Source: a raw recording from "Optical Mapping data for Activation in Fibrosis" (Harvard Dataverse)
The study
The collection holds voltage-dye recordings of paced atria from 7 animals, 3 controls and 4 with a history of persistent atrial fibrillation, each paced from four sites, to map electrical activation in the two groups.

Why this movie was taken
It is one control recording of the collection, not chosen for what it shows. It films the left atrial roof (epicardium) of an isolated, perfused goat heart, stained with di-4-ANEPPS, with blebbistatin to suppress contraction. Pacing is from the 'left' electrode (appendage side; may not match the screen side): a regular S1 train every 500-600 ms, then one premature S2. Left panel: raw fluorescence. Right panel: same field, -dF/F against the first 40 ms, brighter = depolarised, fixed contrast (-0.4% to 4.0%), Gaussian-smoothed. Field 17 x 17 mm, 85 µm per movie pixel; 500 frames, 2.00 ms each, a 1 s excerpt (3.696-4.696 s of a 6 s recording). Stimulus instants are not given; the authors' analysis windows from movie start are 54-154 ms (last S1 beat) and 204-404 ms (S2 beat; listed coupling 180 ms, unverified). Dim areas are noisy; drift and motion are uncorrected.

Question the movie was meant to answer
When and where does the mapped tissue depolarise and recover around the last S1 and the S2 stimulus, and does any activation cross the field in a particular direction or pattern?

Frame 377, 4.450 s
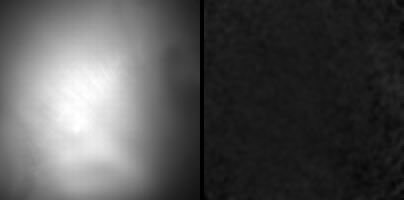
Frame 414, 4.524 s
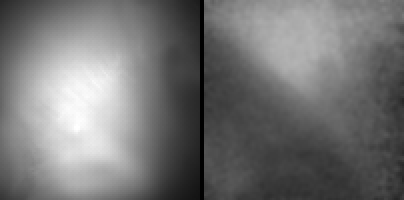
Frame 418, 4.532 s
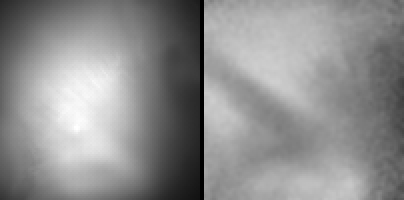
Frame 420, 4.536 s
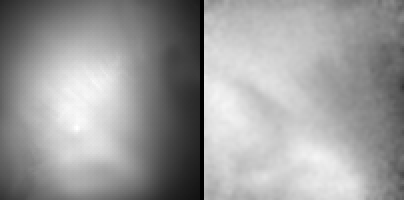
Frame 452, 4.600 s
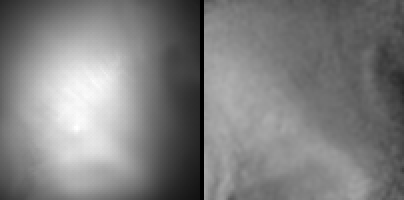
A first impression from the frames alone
An unannounced third beat enters by a different route about 545 ms after S2. Seen: after hundreds of ms of quiet, activation starts at the upper margin at about 4.504 s, not at the margin used by S1 and S2. The background describes only S1 and S2. Inference: sinus return over an interatrial pathway, an ectopic beat, or fusion of either with resumed left pacing, since the former entry margin also fires late (about 4.530 s). Timing helps. A sinus node overdriven by the S1 train should normally return no earlier than its own cycle, which must exceed the S1 interval. A 545 ms return therefore suits sinus rhythm if S1 was near 500 ms, but fits an ectopic or triggered source better if S1 was near 600 ms.

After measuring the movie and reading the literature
A third heartbeat enters from the top
About half a second after the last paced beat, one further full beat crossed this goat's left atrial roof, starting at the top edge of the view instead of the left and meeting a second front in the lower half; the heart's own pacemaker is the likely but untested source.

What cannot be tested comes first: there is no stimulus record, ECG or right atrial signal, and only one return beat from this heart, so its source is inferred.

What is seen is clear. After the last regular beat and one premature beat, both entering this control goat's left atrial roof at the left edge, the field is quiet for about 350 ms. Then a third full action potential crosses it. The unprocessed panel dims in the same order, so neither the -dF/F display nor smoothing made it; the 1 s excerpt does hide what came before and after.

The route differs. The first pixels rise at the top edge at 4.502 s. The top leads the left margin by 14-20 ms, whereas in the paced beats it followed by 6-10 ms, at every threshold. The paced maps agree at r 0.99; the third relates to them at -0.42 and takes 20 ms, not 9 ms, to cover the field. The upper front moves toward the lower left at an apparent 30-36 cm/s. Before it arrives, the lower half rises almost together, as a separate second maximum, and the diagonal stripe between fires last.

Is the late left margin resumed pacing? Probably not, but this is less settled than the entry site. The paced map, shifted in time, fits the other paced beat to 0.2-0.5 ms but the third beat's lower half only to about 2.5 ms. Against my reading, the left margin's lead over the bottom vanishes rather than reverses, and late in the upstroke the left margin resembles a paced beat. I keep 9% for fusion.

The simplest source is the heart's own rhythm. The protocol ends with a single premature beat and its top electrode faces the aorta, the side from which Bachmann's bundle would arrive; several entries with colliding fronts are known in human sinus rhythm. Of six hearts viewed, three show a beat after post-S2 quiet, all by a route unlike S1, but only two from the top edge; G19011's change is partial (r +0.4), G19013 enters upper left, two show none, and one shows a run on the paced route. An ectopic focus near the top would look alike. Timing cannot separate them: the pause is 540 ms if the premature beat reset the sinus node, 710 ms if not.

The nearest paper, PMC8496790, analyses only the paced pair and excluded one top-first unplanned beat in another animal. What remains new is a single mapped return beat: real, correctly noticed and probably ordinary.

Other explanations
1. Ectopic or triggered beat near the top margin, right atrium or a vein: about 18%. For: timing, confined entry. Against: nothing specific; no further beat within the 160 ms left of the clip, which is weak.
2. Resumed left pacing, alone or fused: about 9% (alone <1%: left would lead). Against fusion: shifting the S1 map fits S2 to rms 0.2-0.5 ms (positive control) but b3's lower half only to 2.5-2.7 ms and left strip to 1.25-1.9 ms; the 5-9 ms lead of left over bottom vanishes (-0.6 to +0.5 ms). For fusion: the lead vanishes but is not robustly reversed (the 1.6 ms reversal at steepest rise is under one frame); at 75-90% rise the left wedge leads the lower-left corner by 1.8-2.4 ms, as in S1; at 75% the left edge fits S1 to 0.53 ms; below the diagonal r with S1 is 0.70 at the 25% level, though slope only 0.20.
3. Top-electrode stimulus: about 4%. Same entry side; one wire set per recording by protocol, but no log.
4. Re-entry/echo of S2: about 1%; some 350 ms of quiet in the field, though tissue outside is unseen.
5. Artefact: <1%. Unprocessed panel shows it.

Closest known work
Nearest: PMC8496790 (opened): same preparation and field; one unpaced top-first beat in another, AF-history animal, excluded and not mapped; direction-dependent conduction in paced AF hearts. New here: only a mapped, unpaced return beat in a control heart.
PMC8658171 (opened, passages): human Bachmann's bundle in sinus rhythm; common right-to-left route, several entry sites, fronts ending at areas of simultaneous activation. Same principle; differs in species, site, electrodes.
PMC7355925 (opened, passages): sinus wavefronts reach the left atrium by coronary sinus, fossa ovalis and Bachmann's bundle. Same principle; not the goat roof.
PMC7423861 (opened, passages): human epicardial sinus maps including posterior left atrium; counts conduction disorders, no post-S2 return beat in the passages read.
PMC11993803 (not opened, abstract only): septopulmonary and septoatrial bundles of the roof with fat between; possible layer basis.

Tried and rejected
Splice, display or -dF/F artefact: rejected on the unprocessed panel (G19011). Smoothing as cause of the route change: rejected, since the top-left difference is 14-20 ms (7-10 frames) against 1.4 ms and 1 camera-pixel smoothing. My earlier claim that left and bottom reverse their order: withdrawn, sub-frame and threshold-dependent. Blur of the upper front as cause of the lower rise: not supported, two maxima with a trough; light from depth is not excluded. Slow conduction by the paper's <20 cm/s rule: essentially none (0-0.4% of pixels). Choosing the source from timing: rejected. Ten searches found no goat roof map of a post-S2 return beat.

